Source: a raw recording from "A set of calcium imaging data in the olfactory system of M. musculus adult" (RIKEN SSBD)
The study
Two-photon GCaMP imaging in living mice of sensory neurons, their axon terminals in olfactory bulb glomeruli, and mitral/tufted cells. The collection compares activity during nasal airflow (natural breathing, artificial sniffing or continuous flow) and during odors at several dilutions.

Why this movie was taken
It is one odor trial, acetophenone 1:100 (inferred from the label), in a tracheotomized mouse with artificial sniffing, one cycle per 0.6 s (inferred). GCaMP3, brighter when calcium rises, is in mitral/tufted cells, probably dendrites in glomeruli (inferred). Both panels show the same 366 x 24 µm strip, 0.66 µm per pixel. Top: gray fluorescence. Bottom: dF/F against the 48-53 s mean: black no change, red +30%, yellow +80%, white +150% or more, blue -25%, cyan -50%. The 276 frames are 0.101 s apart, each the mean of 3 scans, covering 48.0-75.8 s of an 81 s recording. Exposure lasts 12 s; onset was not recorded and is inferred at about 55 s. The map is blurred by 4 µm, detector offset is not subtracted, and motion and bleaching are uncorrected.

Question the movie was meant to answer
Does mitral/tufted calcium signal change around the odor exposure and with the sniff cycle, and if so where, when and in which direction?

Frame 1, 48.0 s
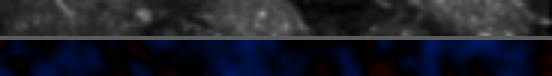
Mitral and tufted cells are the olfactory bulb's output neurons, and most send one apical dendrite into a glomerulus, where it branches into a tuft. Axons of sensory neurons sharing one odorant receptor converge there and release glutamate onto the tuft, while periglomerular and short-axon cells provide inhibition. Excitation opens calcium-permeable channels, so GCaMP3 brightens; inhibition or loss of input can dim it if the cells were already active. Airflow alone can drive this circuit, at least partly because sensory neurons are mechanosensitive as well as odor-sensitive (PMC7378796). Here the tracheotomy separates sniffing from breathing, and acetophenone will test whether odor adds to, or suppresses, any sniff-driven activity.

The finely textured, rounded labelled domains, roughly 60-75 µm across where their edges show, are probably glomerular tufts cut by the strip. The dark gap between two of them probably holds few labelled processes, and the compact bright spot of about 10 µm could be a juxtaglomerular tufted cell body or a thick dendrite.

The cells are in their pre-odor state, with calcium near its mean. The central and far domains sit only about 4% below it, which could be a low phase of the sniff cycle, but one frame cannot separate that from noise or slight movement.

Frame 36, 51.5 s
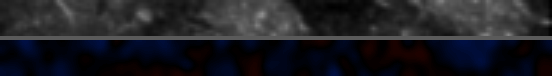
The central glomerulus fires in brief, whole-tuft calcium transients before the inferred odor onset, while the far glomerulus beats with the sniffs. The central dendrites rise together to about 20% above the mean at 49.0 s and 15% at 50.8-50.9 s, each time returning near or below it within about 0.6 s. The rise fills the domain and stops near its edge while the texture stays in place, so shared excitation is likelier than movement. Known mechanisms for such synchrony are common sensory input, bursting external tufted cells, glutamate spillover and gap junctions between tufts.

The domain on the far side of the dark gap does not join in. It swings by roughly 10% from trough to peak, with peaks near 48.2, 48.8, 49.4, 50.0, 50.6 and 51.2 s: one per 0.6 s sniff, as expected if airflow alone drives it. The domain beside the bright spot fluctuates weakly, reaching about 8% at 50.2 s, when the central one is low, so each glomerulus seems to be driven separately.

The central bursts are nearly three sniffs apart and do not recur on every cycle. Intermittent sniff responses or spontaneous bursts both fit. Its earlier dip is probably its resting level between transients, because the reference mean includes them.

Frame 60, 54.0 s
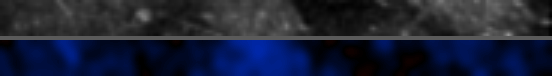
The central glomerulus has gone quiet, while its neighbour across the dark gap keeps a regular sniff rhythm. The central tuft's calcium stays near or below the mean with no burst, and from 53.8 to 54.0 s it is about 11-13% low across the domain. This could be the floor between bursts, as input wanes or periglomerular inhibition curbs tonic firing. The domain beside the bright spot also slides to about 6% low and a thin process dims, so a small focus shift may contribute. Odor onset is inferred to come later, and a single dip does not establish odor suppression.

The far tuft peaks at 51.8, 52.3, 52.9 and 53.6 s, with troughs 6-11% below the mean at 52.1, 52.7, 53.4 and 54.0 s. That is one cycle per 0.6 s sniff, continuing the beat seen since 48.2 s, and the peaks are mostly only 1-3% above the mean. So regular a rhythm fits airflow driving this tuft's sensory input on every sniff, although the sniff itself was not recorded. The central tuft does not share the beat and the dark gap barely changes, which argues against one shared movement as the main cause.

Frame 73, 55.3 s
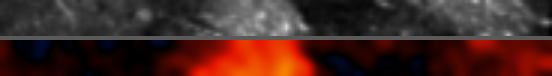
The central glomerulus abruptly leaves its quiet state, and its tuft fires the strongest calcium transient so far. Apart from a brief return near the mean at 54.4 s, its dendrites stay about 5-12% low until 55.2 s. At 55.3 s they average nearly 40% above the mean, so fluorescence jumps by about half within 0.1 s. Bright points brighten in place and the rise stops sharply at the dark gap, which fits a synchronous burst of glutamate-driven depolarization, not movement.

The timing matches the inferred odor onset, so acetophenone is probably now adding to airflow drive. This tuft also fired before, less strongly, but three other trials of the same odor show the same jump at 55.1-55.2 s, which a spontaneous burst would not do.

The far tuft peaks at 54.2 s, by about 10%, and at 54.8 s, keeping its one-per-sniff rhythm, and climbs again to about 11% at 55.3 s. A small process beyond it also rises, to about 20%, in the same frame as the central burst. The domain beside the bright spot is slightly raised, by about 5%, at 54.9-55.1 s but does not join the burst.

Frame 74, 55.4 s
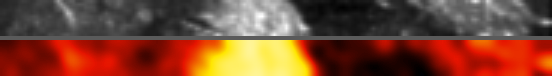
The burst is now recruiting other glomeruli. The central tuft goes from about 35-55% to roughly 90-120% above the mean in 0.1 s, as firing continues or GCaMP3 catches up with calcium already inside. The far tuft reaches about 30-50%, and the domain beside the bright spot, near its mean at 55.3 s, rises by about 20-40%, so it joins after all, one frame later.

The gap changes far less, and domains on both sides rise together, which fits a shared drive better than activity spreading outward from the central tuft. A sniff carrying acetophenone could excite several receptor types with different strengths and delays; strong airflow drive remains possible. Near the compact bright spot the rise is weak, so that cell, if it is one, is not clearly recruited.

The thin process and dendrites also look sharper, so a focus shift may inflate the weaker rises, though it is unlikely to explain the central one.

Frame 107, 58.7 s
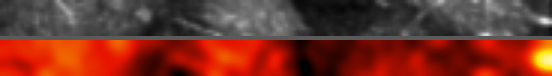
Acetophenone now drives all three main glomeruli sniff by sniff, while the central one's large response fades. Its tuft passes 150%, the map's ceiling, over most of its area at 55.6-56.8 s, then falls to about 92% at 57.6 s and 27% at 58.7 s. Small bumps at 57.2, 57.8 and about 58.4 s, one per sniff, ride on this decline, so its sensory input has not stopped but is losing effect. Receptor adaptation, presynaptic inhibition of sensory terminals and periglomerular inhibition could all contribute.

The far tuft does not fade. It swings between about 20% and 42-45%, peaking at 56.1, 56.7, 57.2, 57.8 and 58.4 s: its pre-odor rhythm, at the same timing but more than twice as large. Odor therefore amplifies this tuft's sniff-timed drive.

The domain beside the bright spot peaks near 93% at 55.7 s, then about 77, 55, 40, 38 and 39% on successive sniffs, each 0.1-0.2 s after the far tuft. The small process beyond climbs to about 90-112% and also rises with each sniff. Weakly labelled processes in the gap reach about 30% by 56.5 s, out of step with the far tuft. These different timings argue against shared movement.

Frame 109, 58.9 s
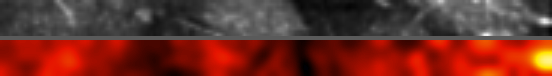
Within about a third of a sniff cycle, the glomeruli move in opposite directions, as the sniff hands activity from one to the next. Mitral/tufted dendrites in the domain beside the bright spot fall from about 37% to 23% above their mean, stepping down in both frames, and the central tuft slips from about 27% to 16%. The far tuft bottoms out near 15% at 58.8 s, then brightens to about 29% by 58.9 s, while its texture stays in place.

The falls are slow enough to be calcium clearance and GCaMP3 decay between bursts of input, without extra inhibition. The far tuft's rise comes on its regular 0.6 s beat, so it is probably fresh excitation from sensory neurons whose receptor responds at a different sniff phase. Opposite changes argue against one shared brightness shift.

The central tuft shows no such upturn here, so its small sniff bumps are fading along with its mean. The small process beyond the far tuft stays close to 100% up, rising slightly with the far tuft.

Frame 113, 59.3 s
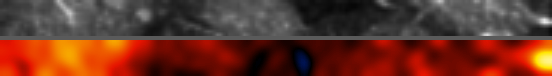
Two glomeruli again fire in sequence within one sniff cycle, while the central one is left out. The far tuft's dendrites climb to about 39% above the mean at 59.0-59.1 s, then drop to roughly 18% by 59.3 s. The domain beside the bright spot reverses its fall, going from about 23% to 50% at 59.2 s, its largest peak since 56.8 s, and only begins to dim at 59.3 s. Its texture stays in place and the rise ends before the bright spot, so renewed excitation is likelier than movement.

The lag between peaks, between 0.1 and 0.2 s, is similar to that on the preceding sniffs, which fits odor- or airflow-driven input arriving at a different, repeatable sniff phase in each glomerulus. The central tuft keeps sliding to about 7%, so this drive does not reactivate it; adapted sensory input or inhibition, perhaps from neighbouring glomeruli, could explain that. The slight negative patch at its edge with the gap may be a small shift. The small process beyond the far tuft stays at least 100% up.

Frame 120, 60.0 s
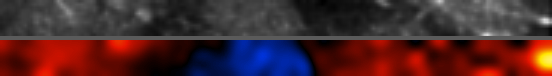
The central glomerulus drops below its pre-odor mean while its neighbours stay active. Its tuft slides steadily from about 7% above the mean, crosses it at 59.5 s and is about 14% below by 60.0 s. With odor probably still present, periglomerular inhibition or weakened sensory input could be curbing tonic firing. But this tuft was equally low at 54.0 s, so the dip may be its quiet floor, not odor-specific suppression.

The far tuft brightens again to about 38% at 59.6-59.7 s, roughly one 0.6 s sniff after its last peak, then falls to about 13% by 60.0 s. The domain beside the bright spot decays to 26%, regains about 33% at 59.8 s and falls to 19%. This smaller peak again comes about one sniff after its last and 0.15 s behind the far tuft, in the order seen on each sniff since the inferred onset, which strengthens the case for sniff-timed input. The small process beyond remains strongly raised but is not flat: it goes from about 88% to 108% and back to 85%, peaking with the far tuft.

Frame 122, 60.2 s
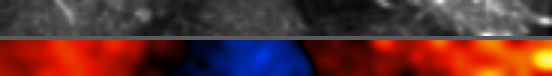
The two outer glomeruli begin another round of excitation in the same order, while the central one sits it out. The far tuft climbs from about 13% above the mean to 29% at 60.1 s and 40% at 60.2 s, its dendrites brightening in place. The domain beside the bright spot is still flat near 17% at 60.1 s and rises only at 60.2 s, to about 27%. The far tuft has now peaked on nine successive sniffs since the inferred onset, at intervals close to 0.6 s, so sniff-timed input with a different delay for each glomerulus is convincing. Airflow sets the beat already present before odor, and odor probably supplies the larger swing.

The central tuft stays about 15% low with no matching rise. Its sensory neurons may be adapted or barely driven by these sniffs, or inhibition may cancel their input; calcium alone cannot tell. The gap hardly changes, which argues against a general brightness shift. The small process beyond the far tuft remains strongly raised and climbs from about 85% to 97%, so it follows the sniff too.

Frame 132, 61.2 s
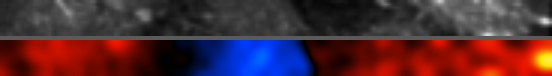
The outer glomeruli complete this round and fire another, while the central one sinks further. Mitral/tufted dendrites beside the bright spot peak at about 45% at 60.4 s, as the far tuft is already decaying. The far tuft rises again by 60.7 s and reaches about 44% at 60.8 s, as strong as before, when its partner is just leaving a trough near 26%; that partner then reaches only about 34% at 60.9 s. The preserved order and roughly 0.6 s spacing further support sniff-timed input with different delays. Beside the bright spot, larger and smaller peaks have alternated since 59.2 s, so each sniff may not drive it equally. Both tufts fall to about 20% by 61.1-61.2 s, consistent with calcium clearance between inputs.

The central tuft deepens gradually from about 16% to 23% below its mean, with no burst. That is below its earlier floor, so active inhibition or loss of tonic input during odor becomes more plausible. Bleaching could add to the drop, but the raised neighbours argue against a general dimming. The small process beyond the far tuft swings between about 82% and 107% with the sniffs.

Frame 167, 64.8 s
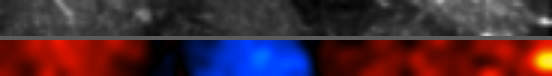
The central glomerulus settles into a steady low-calcium state while the outer glomeruli keep answering every sniff. Its tuft holds at about 22-25% below its pre-odor mean, slightly lower in its core, at all sniff phases through 64.8 s, with barely 1% of sniff-timed change. Because it levels off instead of sinking further, bleaching is a poor main explanation. The drop is deeper and more persistent than the pre-odor lows, favoring reduced tonic firing through weakened sensory input or periglomerular inhibition. In other glomeruli, dimming of mitral/tufted calcium was nearly always matched by less glutamate input (PMC8059884), but calcium alone cannot separate these.

The far tuft peaks at about 40-43% on each of six further sniffs, from 61.4 to 64.5 s, and returns to 15-20% between them. It shows almost no adaptation, although the same odor quickly exhausted the central response. The domain beside the bright spot follows each peak by roughly 0.1-0.2 s, more weakly and less evenly, at about 22-33% with troughs of 10-20%, so its drive is waning. The small process beyond alternates between about 80% and 105%, with the far tuft.

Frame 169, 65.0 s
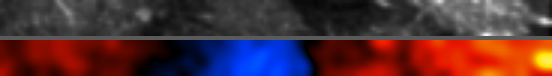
The far glomerulus still fires a full sniff-sized transient about ten seconds after the inferred odor onset. Its mitral/tufted dendrites climb from about 16% above the mean at 64.8 s to 24% at 64.9 s and 38% at 65.0 s, brightening in place across the tuft. That nearly matches the rises around 60 s, so its sensory input has hardly adapted.

The rise also falls ten 0.6 s cycles after the 59.0-59.1 s peak, with a peak on each cycle between, which is strong support for sniff-locked input. Beside the bright spot, the dendrites meanwhile slip from about 19% to 13%, consistent with calcium clearing before their own, later input.

The central tuft's core stays about 25-30% low, so this sniff does not visibly excite it. Either its sensory input is ineffective or inhibition still offsets it. Airflow probably sets the timing and odor the size, since the pre-odor beat kept the same period but swung by only about 10%.

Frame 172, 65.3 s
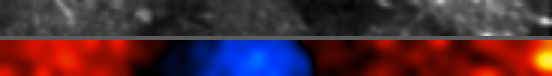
The two outer glomeruli hand over activity within one sniff, in the same order as on every sniff since the inferred onset. The far tuft holds its peak of about 36-38% above the mean through 65.1 s, then falls to 26% at 65.2 s and 17% at 65.3 s, its dendrites dimming in place. That is fast but compatible with input ending and calcium clearing; extra inhibition is not required. Beside the bright spot, mitral/tufted dendrites climb from about 14% to 19%, 22% and then 24% by 65.3 s, so the slip at 64.9-65.0 s was probably the trough before their own input. The lag of about 0.2 s resembles the earlier rounds, supporting glomerulus-specific sniff timing that persists late in the inferred exposure.

The central tuft's core stays 25-30% low while both neighbours swing, so no brief excitation appears at these phases, although weak input cancelled by inhibition could go unseen. The small process beyond the far tuft eases from about 93% to 85% as the far tuft falls: high sustained calcium with a smaller sniff-timed part on top.

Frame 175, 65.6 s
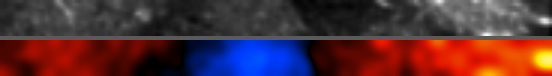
The far glomerulus begins its next round of excitation one sniff after the last. Its mitral/tufted dendrites bottom out at about 10-15% above the mean at 65.4 s, then climb to 20-25% at 65.5 s and 35-45% at 65.6 s, brightening in place across the tuft. The previous rise reached similar strength at 65.0 s, so these two consecutive late rounds fit the 0.6 s sniff interval and show little further loss of response between them.

Beside the bright spot, the dendrites peaked at 65.3 s and fell to about 15-20% by 65.5-65.6 s. That tuft is therefore at its trough while the far one rises, as in earlier rounds, which strengthens the case for a stable, glomerulus-specific delay. Its calcium is probably clearing between inputs.

The central tuft's core stays about 25-30% low throughout this cycle, so sniff input still produces no visible excitation there. Sustained inhibition and ineffective sensory drive remain equally possible.

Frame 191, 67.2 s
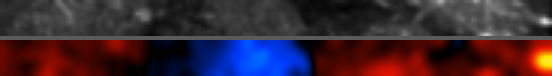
The outer glomeruli keep taking turns within each sniff, and the far one ends this stretch in an ordinary trough. Its dendrites peak at about 40% above the mean at 66.3 s and 41% at 66.8 s, and fall to about 12% at 66.0 s, 15% at 66.6 s and 9% at 67.2 s. Beside the bright spot, the dendrites follow by 0.1-0.2 s but ever more weakly, with peaks of about 26% at 65.8 s, 21% at 66.4 s and 19% at 67.0 s and troughs near 10%. The same odor therefore still drives one tuft at full strength while its neighbour's response slowly declines.

The last far-tuft fall comes near the inferred end of odor, but 9% is barely lower than the 10-12% of earlier troughs, so it does not yet show drive lapsing. Weakly labelled processes in the gap brighten from about 9% to 20% just as the far tuft falls. They have kept this different phase throughout the odor, so they may belong to another, dim glomerulus.

The central tuft's core stays about 25-30% low, with no rebound yet. The small process beyond the far tuft has sagged somewhat, swinging between about 70% and 96%.

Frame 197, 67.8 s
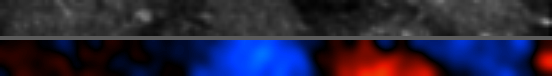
The odor-driven excitation now collapses across the outer glomeruli, which fits acetophenone leaving the nose near its inferred end. The far tuft had peaked on every sniff and was due another rise around 67.4 s, but instead its dendrites slide from about 9% above their mean, cross it by 67.5 s, and reach 11-13% below by 67.7-67.8 s. Beside the bright spot, the dendrites fade from roughly 10% to their mean, also without a clear rise.

The small process beyond the far tuft, raised for about twelve seconds, drops from about 76% to 23%. This joint fall makes its earlier signal more likely odor-dependent calcium than a position shift. Odor therefore supplied most of the outer tufts' sniff-timed drive, and three other trials of the same odor show the same collapse between about 67.0 and 67.5 s.

The far tuft's undershoot could be post-odor inhibition, adapted airflow input or simply its quiet floor, since it dipped similarly at 52.7 s. The gap's weakly labelled processes stay at about 20-25%, arguing against general dimming. The central tuft's core stays 25-30% low, so any inhibition or input loss there has not yet lifted.

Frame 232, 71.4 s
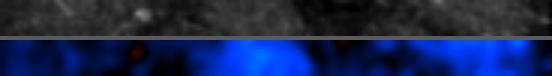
The circuit settles into a low-calcium state after the inferred end of odor, and a weak sniff rhythm returns to the far glomerulus. The small process beyond it finishes its fall, from about 23% to its mean by 68.6 s. Labelled processes in the gap fade more slowly, from about 24% at 67.8 s to 5% at 69.0 s and their mean by 69.3 s. That smooth decline beside the other odor-linked falls suggests real calcium, perhaps in a weakly labelled glomerulus, though focus drift remains possible.

The far tuft deepens to about 22% low by 68.8 s and the domain beside the bright spot slips to 3-8% low. From 69.6 s the far tuft swings again by about 5%, peaking at 69.8, 70.3 and 71.0 s, on the same beat as before and during odor. Airflow therefore still drives it, at about half its pre-odor size. Lingering inhibition or adapted airflow input could explain both the lower mean and the smaller swing; bleaching is unlikely, because the bright spot stays at its mean.

The central tuft is still about 25-30% low, so its depression outlasts the inferred exposure by several seconds and cannot simply require odor to be present.

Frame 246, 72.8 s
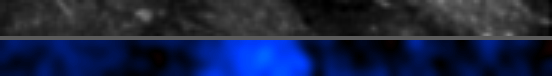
The far glomerulus climbs slowly out of its post-odor low, beating weakly with the sniffs, while the central one stays depressed. The far tuft's mitral/tufted dendrites average about 20% below their mean at 69 s and 17% at 71-72 s, then rise to peaks about 11% low at 72.1 s and 5% low at 72.7 s, brightening in place. Bleaching cannot reverse, so it was not the main cause of this tuft's undershoot. Lifting inhibition or recovering airflow input could explain the slow rise; the height of the last step is one sniff's peak and overstates it.

The peaks at 71.5, 72.1 and 72.7 s keep the 0.6 s spacing seen before and during odor, but the swing is only about 5%, against roughly 25% late in the odor and 10% before it. Airflow therefore still reaches this tuft, while acetophenone supplied most of the earlier sniff-timed drive.

Beside the bright spot, dendrites stay slightly below their mean without a clear transient. The central tuft's core remains 25-30% low, so recovery, like activation, differs between glomeruli.

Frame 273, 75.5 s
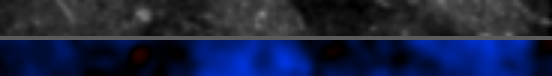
The central glomerulus finally begins to recover, roughly seven to eight seconds after the inferred end of odor. Its mitral/tufted dendrites stay about 25% below their mean through 74.3 s, then step up to about 22% low at 74.4 s, 17% at 75.1 s and 16% by 75.5 s, with bright points in the core brightening in place. That approaches its pre-odor quiet floor, but without the bursts it fired then. Bleaching cannot explain this reversal. A slow return of tonic activity, as inhibition lifts or sensory input recovers from adaptation, fits better, although a small focus shift could add to the brighter core. The same odor's other three trials show a similar late, partial rise.

The far tuft falls to about 15% low by 73.1 s, a sniff trough, then keeps beating every 0.6 s, with peaks at 73.4, 74.0, 74.7 and 75.2 s. Its mean still edges upward, from about 13% low to 10% low, so its recovery continues. Airflow drives this tuft on each sniff by about 5%, half its pre-odor swing. Beside the bright spot, dendrites remain slightly low, with no more than a faint rhythm.

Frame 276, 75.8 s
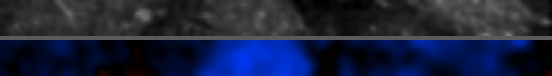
The central glomerulus slips back slightly, while the far one rises on its sniff beat. The central tuft holds about 16% below its mean through 75.7 s, then dims in place to roughly 20% low at 75.8 s. A one-frame dip of this size is within its recent fluctuations, so it does not undo the partial recovery, which other trials of this odor also show. Inhibition or weak sensory input probably still limits tonic activity there.

The far tuft's mitral/tufted dendrites brighten from about 14% low at 75.6 s to 6% at 75.7 s and 7% at 75.8 s. This rise is due one 0.6 s sniff after the 75.2 s peak, so airflow-driven input fits it well, though it is far weaker than the swings of about 25% late in the odor. The opposite changes argue against shared brightening or bleaching. Beside the bright spot, dendrites stay slightly low. About eight seconds after the inferred odor end, the far tuft's airflow rhythm is back at reduced size, but the central tuft's early bursts have not returned.

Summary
Mitral and tufted dendrites gather sensory input in glomeruli, where local inhibition shapes it. Before odor, the far glomerulus already beat weakly, by about 10%, once per 0.6 s sniff, while the central one fired irregular bursts (49.0 and 50.8 s). At 55.3-55.4 s, near the inferred onset, all three main tufts became excited. The central one passed the map's 150% ceiling at 55.6-56.8 s, faded within seconds and fell below its mean by 59.5 s. It then stayed roughly 25% low, with only partial recovery, to 16-20% low, by 75.8 s. Weakened sensory input, inhibition or both could explain this.

The outer glomeruli followed every sniff of the odor. The far tuft peaked at about 36-45% on 20 successive sniffs with almost no adaptation; the domain beside the bright spot peaked about 0.17 s later each time and declined from about 93% to 19%. Excitation collapsed between 67.2 and 67.8 s, near the inferred odor end. The far tuft undershot by about 22%, then slowly recovered while a weak sniff rhythm, about 5%, returned. The same odor therefore produced different responses in neighbouring glomeruli.

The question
Largely yes. Calcium changes around the inferred exposure, with a direction that depends on place and time: the central tuft is high at 55.3-59.4 s, then low to the end; the outer tufts are raised at 55.4-67.2 s and near or below their means afterwards. Sniff-period modulation is clear in the far tuft throughout, with the same timing before, during and after odor and a swing of about 10, 25 and 5%. It is also clear during odor beside the bright spot and in the small process beyond the far tuft. The central tuft shows it only as small bumps on its decline and is nearly flat afterwards. Airflow thus probably sets the beat and odor its size. The order of events repeats in three other acetophenone trials. Sniff pressure and odor timing were not recorded, and no odor-free trial was available. Bursts within the reference period exaggerate central decreases, and focus shift may affect the weakest signals.

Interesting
1. The central tuft switches from strong excitation to a low state that outlasts odor by several seconds. This could be receptor adaptation or lingering inhibition. The switch is certain; its cause is unknown. In other work, dimming of mitral/tufted calcium was nearly always matched by reduced glutamate input (PMC8059884), which favors weakened input. Imaging sensory terminals alongside the tuft, then blocking GABA receptors locally, would separate them.

2. The outer tufts keep the same order on every measured sniff of the odor. Different receptor affinities, mechanosensitivity or nasal airflow could set each delay. I am confident of the order, less of the exact lag, because it spans only one to two frames. Faster imaging with recorded sniff pressure, varied sniff rate and odor dilution, and odor-free trials would test this.

3. A small process beyond the far tuft stays about 70-110% up during odor, with a sniff-timed swing of about 20%, and reaches its mean by 68.6 s. Weakly labelled processes in the gap follow the sniff at yet another phase and fade by 69.3 s. They may belong to other glomeruli with sustained input. The rhythm makes calcium likelier than a position shift, but a calcium-insensitive second fluorophore and volume imaging would confirm it.

